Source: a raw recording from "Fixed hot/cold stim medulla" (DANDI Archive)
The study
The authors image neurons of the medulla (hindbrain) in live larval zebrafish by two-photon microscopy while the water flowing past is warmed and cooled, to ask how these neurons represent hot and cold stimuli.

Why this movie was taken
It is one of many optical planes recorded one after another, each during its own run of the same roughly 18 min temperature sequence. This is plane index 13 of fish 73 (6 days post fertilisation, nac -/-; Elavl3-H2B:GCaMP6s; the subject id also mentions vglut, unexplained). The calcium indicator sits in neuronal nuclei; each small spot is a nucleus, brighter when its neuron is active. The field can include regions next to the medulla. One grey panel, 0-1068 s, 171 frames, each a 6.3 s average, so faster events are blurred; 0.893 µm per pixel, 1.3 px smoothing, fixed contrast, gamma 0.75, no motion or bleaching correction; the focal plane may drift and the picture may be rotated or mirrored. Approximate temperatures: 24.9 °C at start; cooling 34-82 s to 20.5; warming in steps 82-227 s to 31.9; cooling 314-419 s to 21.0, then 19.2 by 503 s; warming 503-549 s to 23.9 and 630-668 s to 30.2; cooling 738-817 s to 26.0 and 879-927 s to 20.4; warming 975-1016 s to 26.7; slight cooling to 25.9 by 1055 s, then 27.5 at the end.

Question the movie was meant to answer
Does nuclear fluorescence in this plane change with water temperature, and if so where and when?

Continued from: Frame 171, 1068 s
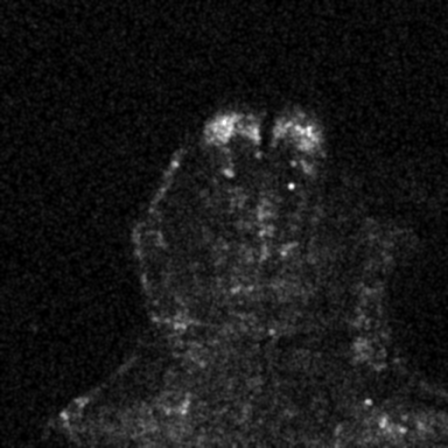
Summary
Zebrafish brainstem neurons receive temperature information from sensory neurons of the skin. When they fire, calcium enters their nuclei and brightens H2B-GCaMP6s, with slow decay. Here, neurons of the paired caudal lobes probably raised calcium whenever the water cooled (50-82, 346-371, 773-817 and 886-917 s), even while it was still 27-28 °C, and lost it when cooling slowed. Transverse-row neurons, the neighbouring clusters and the rostral end brightened later, at about 22-23 °C, in all three deep coolings (69-82, 390-427 and 898-917 s). The rows largely held their signal in the cold and dimmed on warming (88-107, 521-540 and 980-1005 s). Nuclei in one row also brightened briefly after strong heating steps (176, 220-232 and 660-672 s). Other activity had no clear thermal link: a field-wide burst at 584 s, a lateral cell that flared repeatedly in the cold, and rostral cells from 1037 s. The tissue also moved by about 3 µm with temperature, so some nuclei entered or left focus.

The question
Yes, nuclear fluorescence in this plane changes with temperature. Mean brightness falls as the water warms (correlation -0.80), and 168 of 382 nucleus-sized spots were at least 1.5 times brighter in all three deep coolings than in hot water. The rows, clusters and rostral end follow absolute cold below about 22-23 °C; the lobes follow the rate of cooling. Only one or two spots were consistently brighter in sustained heat. Drift is real and blurs single-cell detail, but is unlikely to be the main cause: three other planes of this fish, recorded in separate runs, brighten at the same cold periods, and the same nuclei return at fixed places. An effect of cold on GCaMP itself is also unlikely to explain it, since a plane in another fish dims in the cold. The lobes are caudal, perhaps the inferior olives, which remains unproven.

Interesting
1. The lobes and rows may code different things. Lobe brightness correlates with cooling rate (0.66-0.74) better than with cold below 24 °C (about 0.2), and it fell at 823-867 s while the water was still slowly cooling; the rows show the reverse (0.28 and 0.76). Confidence is moderate, because focus shifts with temperature. Cooling ramps of different speeds ending in long holds, imaged as a motion-corrected volume, would separate rate from cold.

2. Some row neurons may signal strong heating. Three heating steps, ending at 28.6, 31.9 and 30.2 °C, were each followed by a transient in one row, but the step to 26.7 °C was not. At least one nucleus rose in both cold and heat, while a neighbour rose only in cold. They could signal departure from preferred temperature, or swimming. Confidence is moderate for the response, low for its meaning. Graded hot steps with tail recordings would test this.

3. The burst at 584 s probably reflects a swim or struggle. It occurred in steady water, involved many nuclei, and similar bursts occurred at 578-584 s in two other planes. A lateral cell joined it and also flared at 427, 452-465, 496 and 961 s in the cold, so it may belong to a motor or arousal circuit. Confidence is moderate for firing, low for its role. Tail recordings and constant-temperature controls would test it.

